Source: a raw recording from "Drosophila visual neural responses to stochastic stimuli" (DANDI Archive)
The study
The authors altered ion channel expression in single cell types of the fly motion-detection circuit and imaged its direction-selective T4 (light edges) and T5 (dark edges) cells by two-photon microscopy during visual stimulation. T4 receives excitation from Mi1 and Tm3 and inhibition from Mi4 and CT1.

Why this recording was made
It is one of many, across manipulated and control flies, collected to compare T4/T5 responses. This living female carries RNAi against the potassium channel slowpoke in Tm3; the imaged T4/T5 cells express GCaMP6f (brighter when calcium rises). Left: fluorescence, fixed contrast. Right: dF/F against each pixel's 25th percentile in this clip, about -30% (black) to +184% (white), dim pixels damped. The clip covers 0 to 59.69 s in 195 frames, each averaging 4 raw frames (about 0.31 s at the stated 13 Hz; the series header says 3 Hz, taken to be an error), from the first 780 of 12762. Scale, stimulus identity and stimulus times are not stored. Stored frames appear already motion-corrected, so black margins and jumps can occur; stripes or uniform flicker are probably stray stimulus light. The clip was not chosen for its content and may be uneventful.

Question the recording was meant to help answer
How does the response timing of an individual input cell type affect the speed tuning of T4 and T5?

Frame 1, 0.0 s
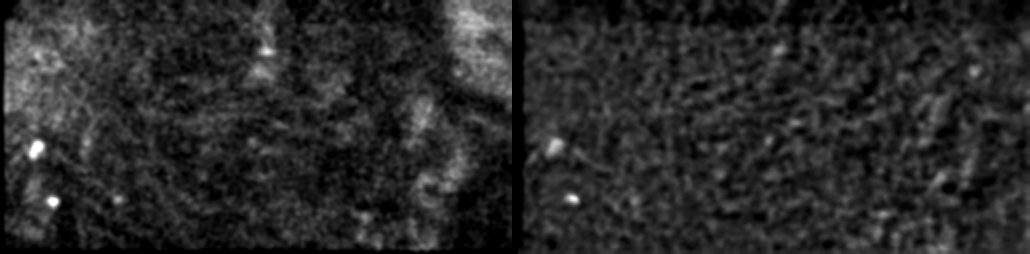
T4 and T5 cells tell the fly which way edges move, T4 for light edges and T5 for dark ones. Each cell compares signals from neighbouring points in the visual world. In T4, fast excitation from Mi1 and Tm3 meets inhibition from Mi4 and CT1, so the relative timing of these inputs should help set which speeds drive it best. In this fly, Tm3 carries RNAi against slowpoke, a calcium-activated potassium channel that in other neurons helps repolarize the membrane. Losing it probably changes how long Tm3 stays depolarized, and T4 would inherit that change. T5 draws on a different set of inputs, so it offers a useful comparison, although GCaMP6f here does not separate the two.

At the start, most of the labelled neurites are near their resting calcium: GCaMP6f is dim across the central tissue, and its dF/F is a fine grain with no coherent active patch. The brighter tissue at both sides barely stands out in dF/F, so its brightness probably reflects dense or strongly labelled processes more than activity. Two compact spots at one edge are above their own baselines, suggesting locally raised calcium, perhaps in boutons or neurite segments. Without stimulus times, I cannot call this a visual response.

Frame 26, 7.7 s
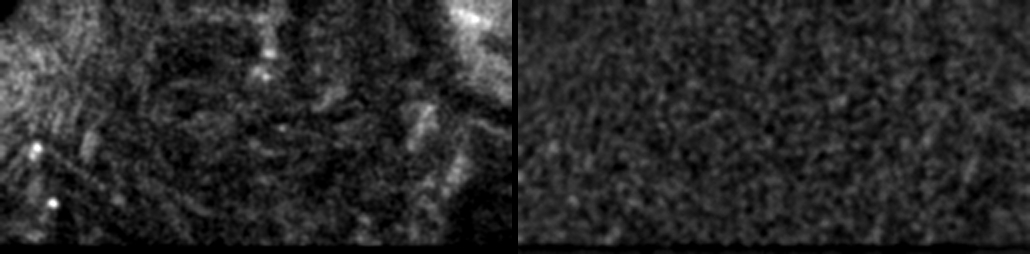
The T4/T5 population stays near resting calcium, with no patch of neurites rising together. The two compact spots lose their excess over baseline during the first 2 to 4 s, yet both stay bright in raw fluorescence, so they are persistently bright structures whose signal declined. GCaMP6f in fly neurons usually decays within about a second, so this slower fade would need calcium that lingers or is cleared slowly.

Small brain movements are at least as likely. A ring with a dark centre in the dense tissue nearby sharpens, gives way to fine streaks and then returns, as if the imaging plane were shifting, and one spot briefly leaves a ring-shaped dF/F residue. My earlier suggestion of locally raised calcium in these spots is therefore weaker.

This quiet stretch gives a usable baseline, but says nothing yet about how slowpoke knockdown in Tm3 alters T4 timing. Without stimulus times, silence could mean no stimulus, or one these cells do not respond to.

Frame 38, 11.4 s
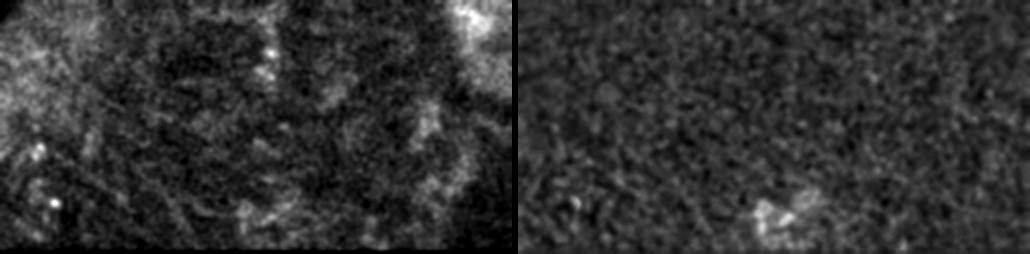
A small group of T4 or T5 neurites has probably just taken up calcium, the first candidate response in this clip. After a quiet stretch to 10.8 s, GCaMP6f rises at the outer border of the central tissue at 11.1 s. By 11.4 s the strongest patches lie one step further in, while most other neurites stay at baseline. T4 and T5 are retinotopic, so a light or dark edge crossing one small part of the visual field could drive neighbouring neurites one after another like this.

Stimulus times are not stored, but a faint uniform glow, visible even where there are no labelled cells, has been climbing since about 9 s. It is probably stray light from a brightening screen. Other flies in this series, genetic controls included, also become active as the same glow rises at this point in their recordings, so a visual response is more likely than spontaneous activity. A brightening screen would favour T4, although GCaMP6f cannot confirm that.

Fine processes nearby change in sharpness, but the landmarks look as sharp as usual, so a shift in depth is a weaker explanation.

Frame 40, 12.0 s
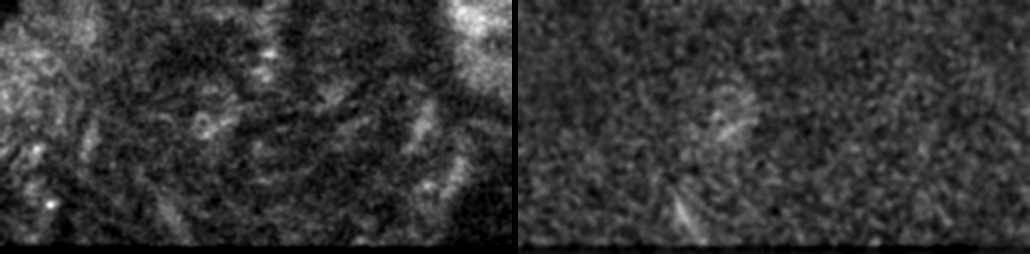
The candidate response now looks more like activity passing through the T4/T5 array than a single local burst. The first cluster loses most of its signal within about 0.3 s. As it fades, neurites further into the central tissue rise at 11.7 s, and by 12.0 s the strongest signal is in a ring-like group deeper still and in a separate oblique process. Because neighbouring cells view neighbouring points in space, an edge crossing the visual field would recruit them in turn like this. The oblique process does not lie on the same path, so it may be an axon or neurite of one of these cells.

The fast fade is no sign of an artefact: in other flies of this series, controls included, active T4/T5 patches typically keep only about half or less of their signal after 0.3 s while the activity moves on. The bright spots and side tissue stay nearly fixed and equally sharp, which favours calcium over a slanted process sliding through the imaging plane. Two steps are too few to give a speed, or any effect of slowpoke knockdown.

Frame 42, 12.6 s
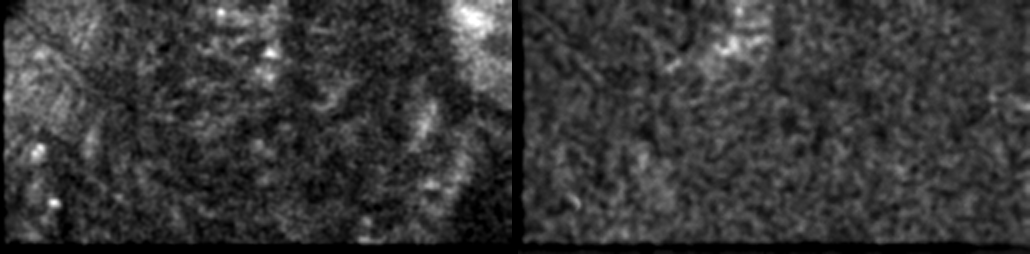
The wave of raised calcium probably keeps moving through the T4/T5 array, now recruiting its third and fourth groups in a row. The ring-like group has largely faded by 12.3 s, when two patches and an oblique strand beyond it light up. By 12.6 s those patches are dim, and the strongest GCaMP6f signal lies further along, beside a chain of bright swellings at the far edge of the central tissue. Since 11.1 s activity has crossed the whole central tissue in about 1.5 s. Successive steps in one direction are what retinotopic neurites would show if an edge swept across their receptive fields, and are hard to explain by unrelated spontaneous bursts.

The chain itself rises only slightly, by about 10%. The separate oblique process does not join this advance: it shrinks to a thin segment, then a faint haze.

The brain has moved a little sideways, as the blank margins show, but its landmarks stay as sharp as in quiet periods. Other flies, controls included, show sweeps at the same time, so a steady drift in depth is now an unlikely cause.

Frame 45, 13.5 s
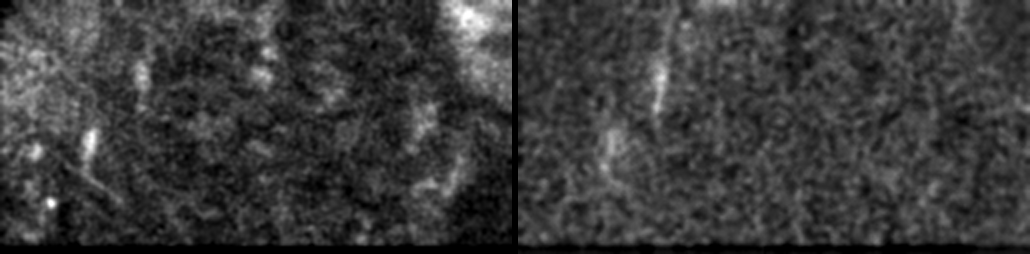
The sweep through the T4/T5 array has probably reached the edge of the imaged tissue, and activity now appears in two slender, roughly parallel processes beside the dense side tissue. The group beside the chain of swellings peaks at 12.9 s, then falls by 13.2 s to a haze at the border. The first process roughly doubles its GCaMP6f signal at 13.2 s and is slightly brighter at 13.5 s, when it looks longer and beaded, like an axon or terminal with swellings. The second, closer to the compact bright spots, is almost unchanged at 13.2 s apart from a faint strand beside it, and is up by about three quarters at 13.5 s.

This order could mean that the edge is now reaching cells that view a further strip of the visual field, or that calcium is rising in another layer. They lie to one side of the earlier path, so they need not belong to the same cells.

The second process was already faintly visible at rest and brightened in place, which favours calcium over new tissue entering the plane. A thin strand beside it has sharpened since 12.6 s, so some focal shift may add to the signal.

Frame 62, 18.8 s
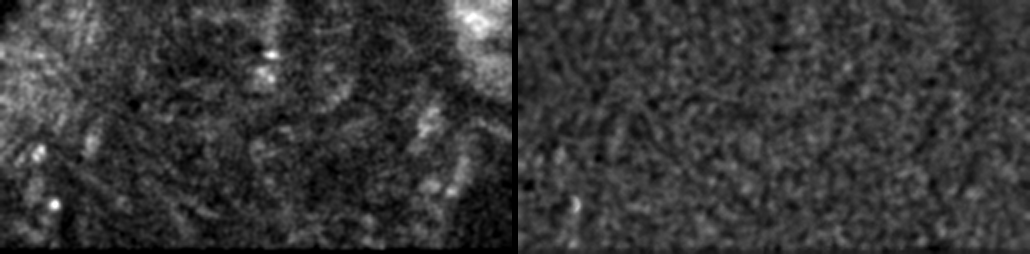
The T4/T5 neurites have returned to rest, and no second wave follows through 18.8 s. The process nearer the compact bright spots is the last to respond: it peaks at 13.8 s, at about twice its resting GCaMP6f signal, while the first is already falling. Both lose nearly all of it by 14.5 s, a decay that suits GCaMP6f once calcium entry stops and pumps and buffers clear the rest. The later one returns to its faint resting appearance in the same place, as a calcium transient should.

The probable stray light from the screen stays high throughout, so the cells are silent under steady brightness. This fits motion detectors, which should respond while an edge crosses their receptive fields and not to the light that remains afterwards.

The quiet period also tests the movement explanation. Fine oblique strands and the compact spots blur and sharpen repeatedly, yet this leaves only small dF/F residues, such as the one at a spot at 18.8 s. Ordinary wobble therefore seems too weak to explain the earlier sweep.

The activity leaves no visible lasting tail, but this alone says nothing specific about slowpoke loss in Tm3.

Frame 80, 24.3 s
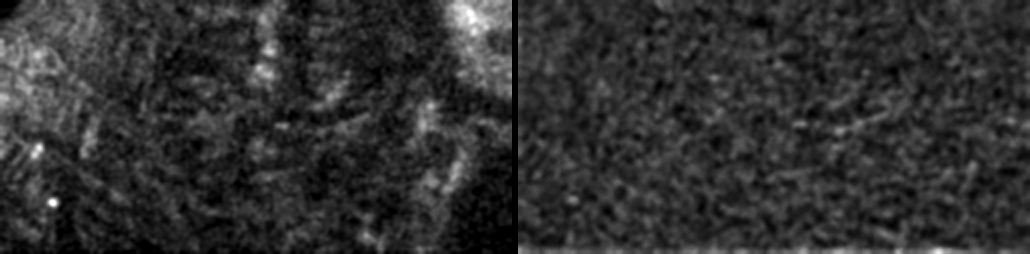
A second cluster of T4 or T5 neurites probably takes up calcium near 23.4 s. GCaMP6f starts to rise at the outer border of the central tissue at 23.1 s, roughly doubles in several patches at 23.4 s, and has mostly faded by 23.7 s. From then to 24.0 s a much weaker haze appears deeper in the central tissue. The order is the same as in the first steps near 11 s, so this may be a weaker sweep in the same direction.

The screen's probable stray light, high until about 21 s, is now falling, and other flies in this series, controls included, are active at this moment too. A dark edge could explain both, which would favour T5, as T5 responds selectively to brightness decrements (PMC5582866). That assignment rests on the glow, not on a T5 marker.

A straight, unbranched process beside the compact bright spots behaves differently. It brightens from 19.1 s, holds a high level from 19.7 to 22.8 s, and drops sharply by 23.4 s. It is faintly visible at rest and the landmarks keep their usual sharpness, so sustained calcium along an axon is possible; a fibre moving in and out of focus is the alternative, and the frames do not decide between them.

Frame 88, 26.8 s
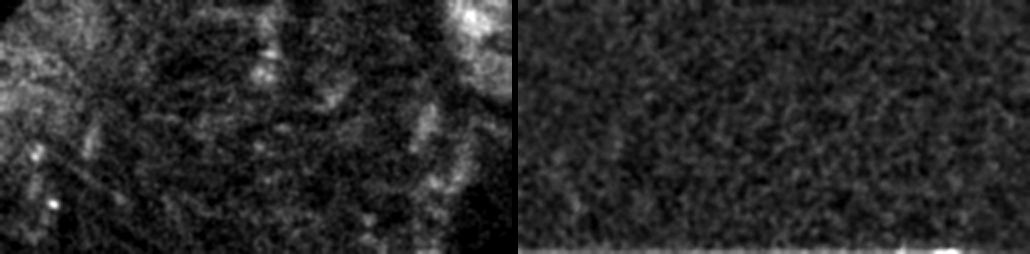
A few T4 or T5 neurites probably take up calcium at the far end of the array, completing the weak sweep that began at the outer border. At 24.6 s a small patch rises beside the chain of swellings. At 24.9 s that patch is stronger, and a compact swelling with a tapering tail appears nearer the dense side tissue. At 25.2 s only the swelling stands out, like a bouton or branch point on a thin process, and by 25.5 s just a slender oblique strand close by is raised; by 25.8 s that has faded too. The path matches the end of the first sweep, beside the chain and then toward the side tissue.

The probable stray light has fallen to its low level by about 25 s, so this activity came as the screen darkened. A dark edge passing over the last receptive fields in view would explain the order and the timing, and would point to T5.

Each flash is small and lasts a frame or two, so one structure alone could be a thin process crossing the focal plane. The sequence is what argues for calcium. The population is then at rest to 26.8 s.

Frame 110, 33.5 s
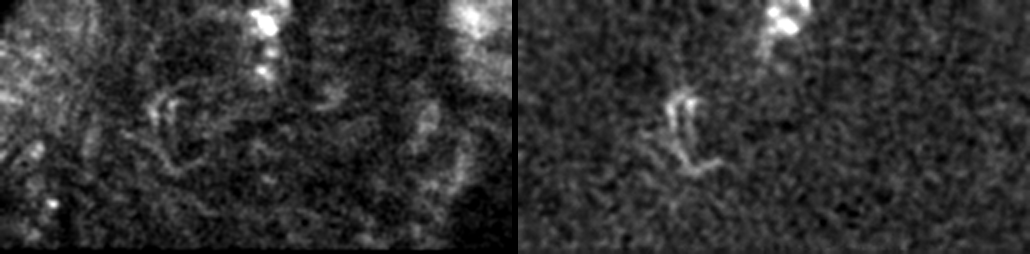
Two separate groups of T4 or T5 neurites have probably just taken up calcium, ending about 7 s of rest. A hooked thin process in the central tissue is faintly raised by 32.9 s and clearer, with side strands, at 33.2 s. The chain of swellings between the two dense side regions starts at 33.2 s at its outer end. By 33.5 s the chain's outer end has at least doubled its GCaMP6f signal, its inner end is up only about a quarter, and the central process has become a fork with two near-parallel branches meeting in the hook.

The chain's swellings were already visible at rest and brighten in place, so boutons or packed neurites of a few neighbouring cells could do this. The fork looks like one or more cells' thin neurites filled with calcium along their length.

The probable stray light from the screen is rising again, and other flies in this series, controls included, become active at this time too. A moving light edge driving T4 is therefore a good candidate. Activity starts at the opposite end of the tissue from the sweep near 11 s, which would fit an edge moving the other way. The landmarks keep their usual sharpness, so focal drift is a weaker explanation.

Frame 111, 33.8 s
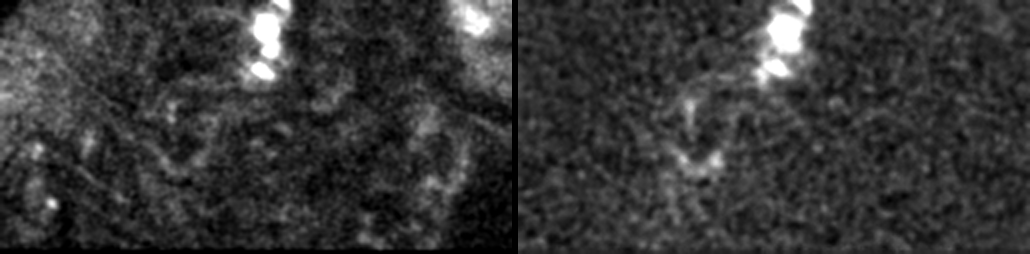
Calcium is probably still rising in the chain of swellings, and the rise now takes in nearly its whole length. At 33.5 s the excess GCaMP6f signal was concentrated at the outer end between the dense side regions. By 33.8 s the swellings nearer the central tissue, only weakly raised before, have about doubled, and much of the chain reaches the top of the dF/F scale. Neighbouring retinotopic neurites recruited in turn by an edge would do this, as would calcium entering successive boutons of one cell. The swellings were visible at rest, so a small focal shift alone is a poor explanation for so large a rise.

The forked process changes within the same 0.3 s: one branch is nearly lost, the other is a short stub, the hook remains with bright points along it, and a faint arched strand now runs from the fork toward the inner end of the chain. Several thin neurites of neighbouring cells lighting in turn could produce this. Similar thin strands flash during the same stimulus-locked bouts in another fly of this series. A single arbor filled with calcium would not lose one branch so quickly, and a local depth shift may contribute.

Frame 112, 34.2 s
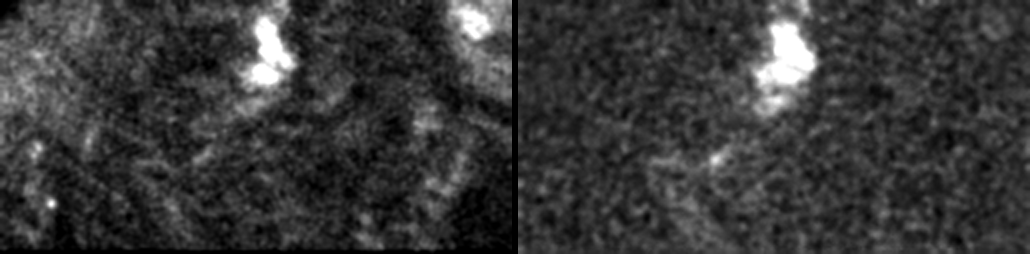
Calcium in the chain of T4 or T5 swellings stays very high, and its leading edge is still advancing into the central tissue. At the outer end, where the rise began, GCaMP6f has started to fall, while the inner end reaches its highest level so far, at least two and a half times rest. There the formerly separate swellings merge into one strongly raised mass, and a fainter, partly ring-shaped patch appears just beyond it. Early fading behind and new recruitment ahead would suit an edge crossing neighbouring receptive fields, or calcium entering successive parts of one cell's terminal.

The compact spots and side tissue hold position, so the whole image has not simply slid along the chain. The chain's signal has now lasted at least 0.6 s, and it moved along the chain with a lag of about 0.3 to 0.6 s from one end to the other.

The fork loses its remaining stub, and most of the hook; one bright point remains, with faint strands running obliquely on either side of it. Thin neurites of different cells may be active in turn here, although these strands are too faint to exclude a change of focus.

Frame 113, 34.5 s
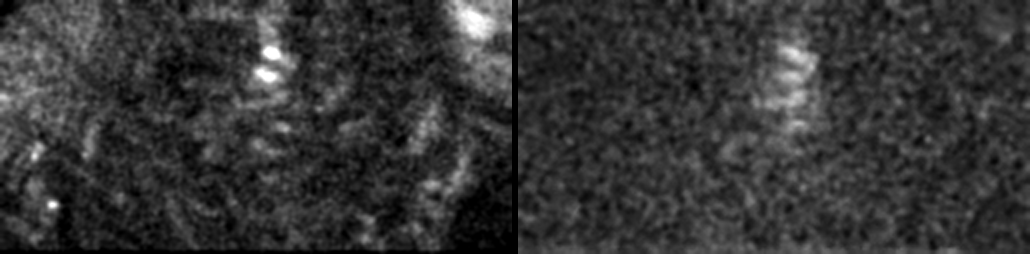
The wave has probably moved on past the chain of T4 or T5 swellings, which is now clearing its calcium. GCaMP6f at the chain's outer end, where the rise began, is down to a small excess; its inner end is still nearly double rest; and tissue just beyond the inner end is now at its own highest level, about twice its resting signal. This order, from the outer end inward, continues the advance seen over the last second. A moving light edge would recruit retinotopic neighbours in this way.

The two main swellings stay distinct in raw fluorescence near their earlier positions, so the decay is roughly in place, as a calcium transient should be when pumps and buffers outpace entry. The fall is steep, but losing half or more of the signal in 0.3 s is usual for T4/T5 neurites in the other flies of this series. The remaining signal is broken into several short bands, which may be separate neurites, or may come from movement during averaging.

The forked process's last bright point has also gone.

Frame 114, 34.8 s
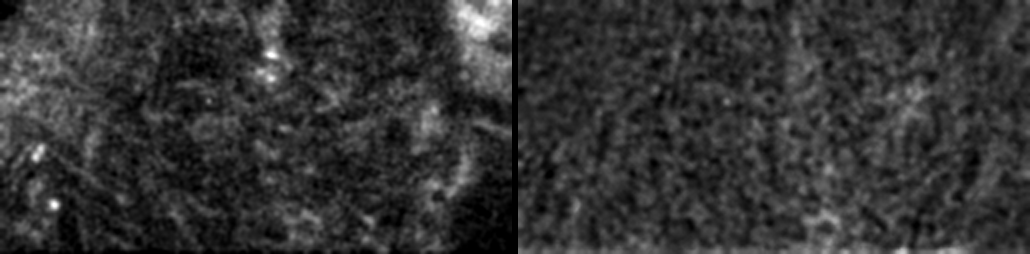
The chain of T4 or T5 swellings has probably cleared nearly all its calcium, and the wave has passed on to the outer border of the central tissue. The chain's GCaMP6f signal falls to about 15% above rest, while the two main swellings stay visible in raw fluorescence close to their earlier positions. They were visible at rest before the rise, so this return in place fits calcium pumped out of the same boutons or neurites. The fall took about 0.6 s, plausible for GCaMP6f.

Tissue just beyond the chain, strongest 0.3 s ago, is also fading. Ahead of it, the border zone with a small ring-shaped patch has risen by about 40%, and neurites near the bright cluster at the side begin to rise more weakly. Activity has thus crossed the central tissue from the chain to the opposite border in a little over a second. That is the reverse of the sweep near 11 s, as expected if an edge now crosses the visual field the other way. Cells preferring the opposite direction would then be the ones responding, which may be why the strongest structures differ, but no marker identifies the subtype.

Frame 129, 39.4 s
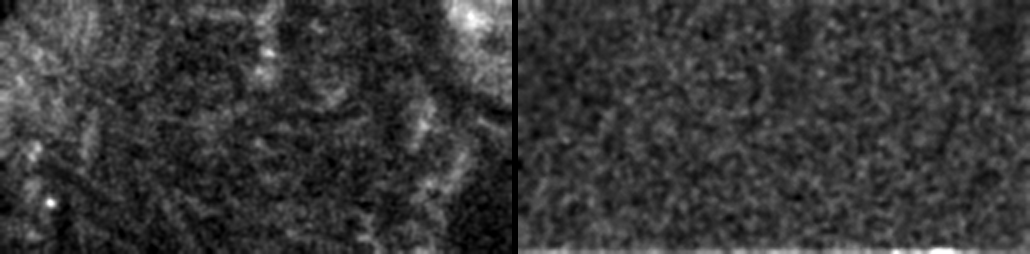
The T4/T5 wave ends at the far side of the tissue, and the population then rests until 39.4 s. At 35.1 s the outer border reaches its strongest level, about half above rest, and neurites around the bright side cluster rise by about 40%, stronger than at 34.8 s. Both fade sharply at 35.4 s and are near baseline by 35.7 s. The ring-shaped patch was therefore part of the advancing response.

The probable stray light from the screen keeps climbing to a high level while the neurites fall silent, so they do not follow steady brightness. The chain's signal does not rebound, and no second group follows. Its cells show no visible lasting tail, as expected if pumps and buffers fully restored baseline. This says nothing specific about slowpoke loss in Tm3.

The only other distinct change is a thin, straight fibre beside the compact bright spots, raised slightly at 35.7 and 36.3 s and lost from dF/F by 36.9 s. It resembles the process seen there from 19.7 to 22.8 s. A brief calcium rise along an axon and a fibre re-entering the focal plane are both possible.

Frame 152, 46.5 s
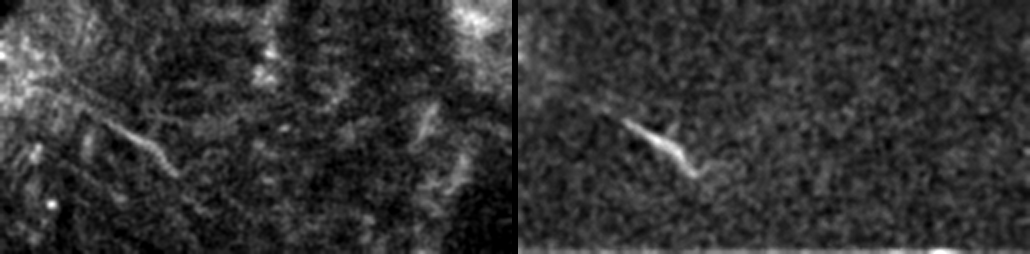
One T4 or T5 neurite has probably just filled with calcium, ending more than 9 s of rest. Through 45.5 s the population shows only baseline noise. A short patch brightens in the central tissue at 45.8 s, and at 46.2 s a process running from the dense side tissue into the central tissue starts to rise. By 46.5 s it is strongly raised in both raw GCaMP6f and dF/F, thickest midway, then bending sharply into a much fainter continuation. A connected axon or neurite of one cell would look like this if calcium channels opened along much of its length. Part of the dense tissue near its origin also brightens, so terminals or branches there may be active too. The chain of swellings rises only about 10%, close to the noise.

The screen's probable stray light has been falling since about 44.5 s, and other flies in this series, controls included, are active near this time. A dark edge, and hence T5, is a reasonable guess.

The process was not distinct in single frames at rest, so a change of focus is possible. The compact spots and other landmarks hold position and sharpness, however, which leans towards calcium.

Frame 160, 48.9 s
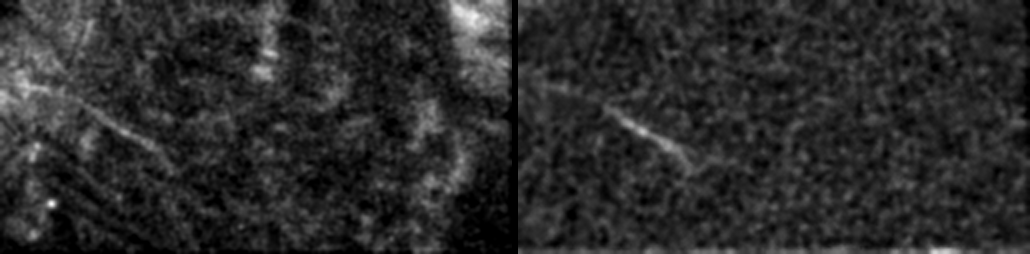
The same T4 or T5 neurite keeps its calcium raised for at least 2.4 s, strongest near 47.4 s and only slightly weaker afterwards. Its bend and faint continuation reappear almost unchanged, and a thin arched segment, clearest from 47.1 to 48.0 s, appears to link it to the dense side tissue. This suggests one connected process, perhaps an axon entering a layer of terminals.

Other neurites do respond, but weakly. Near the outer border, tissue rises about 20% at 47.1 to 47.4 s, and neurites around the bright side cluster rise by a similar amount at 47.4 s, both gone by 48.0 s. These are the last places reached by the sweep near 35 s, so a faint sweep in that same direction is likely. Other flies of this series sweep in the same sense at 34 and 47 s, here while the screen's probable stray light is falling, which suits a dark edge.

The long-lasting neurite is the exception. A passing edge should raise it only briefly, so calcium must keep entering, or a fibre has come into focus and stayed there. Parallel strands near the compact spots also become clearer by 48.9 s, so the second remains possible.

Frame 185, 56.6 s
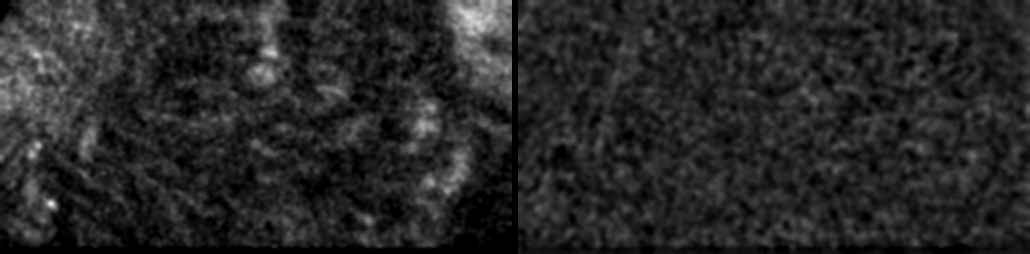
The T4/T5 neurite that lit up at 46.5 s finishes fading, and the population returns to resting calcium. Its GCaMP6f signal is still near its plateau at 49.8 s, falls to about half by 51 s, and leaves a weak remnant that is almost gone by 55.4 s. The bend and the link to the dense side tissue are lost by 51.4 s, leaving a short broken segment; at 52.9 s a stubby swelling remains on the same line.

The remnants stay on the original path, as a calcium signal fading in place should. Yet the plateau lasted more than 3 s and the loss went piece by piece, too long for one brief calcium entry: either calcium kept entering while pumps removed it, or the fibre slowly left the focal plane. A separate steep strand beside it at 51.4 s, and faintly again at 56.6 s, shows that thin fibres do change focus here, but the landmarks keep their usual sharpness. The frames do not decide between the two.

The screen's probable stray light is low again and nothing else responds. One slow neurite without a control counterpart cannot be tied to altered Tm3 input.

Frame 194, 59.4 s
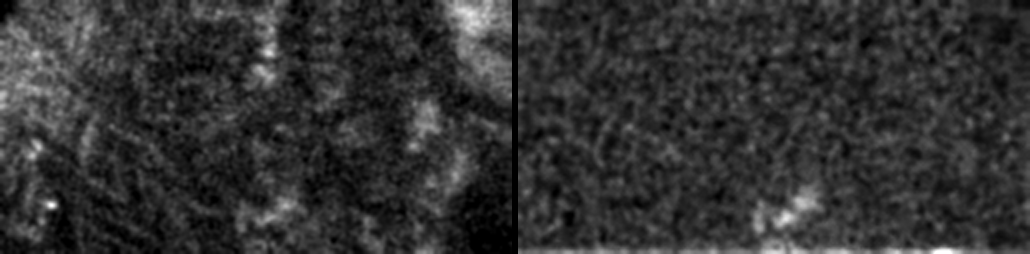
A small group of T4 or T5 neurites has probably just taken up calcium, and it is the same group that began the sweep near 11 s. GCaMP6f rises faintly at the outer border of the central tissue at 59.1 s, and at 59.4 s three adjoining patches a step further in brighten together in raw fluorescence and dF/F. Both the place and the two-step order repeat the 11.1 and 11.4 s steps, 48 s later. Neither a random burst nor a chance drift in depth should return to the same neurites in the same order, so a repeated visual stimulus is now the best explanation.

The probable stray light from the screen has been climbing since about 57 s, as it did from about 9 s, and other flies in this series, controls included, respond again at this time. A light edge moving as it did near 11 s would explain all three, and would favour T4.

The tissue is also shifting: a steep strand by the dense side tissue briefly sharpens at 57.8 s, and from then the blank margin beyond the border fills, making the bright rim itself an artefact. The patches extend well inside that rim.

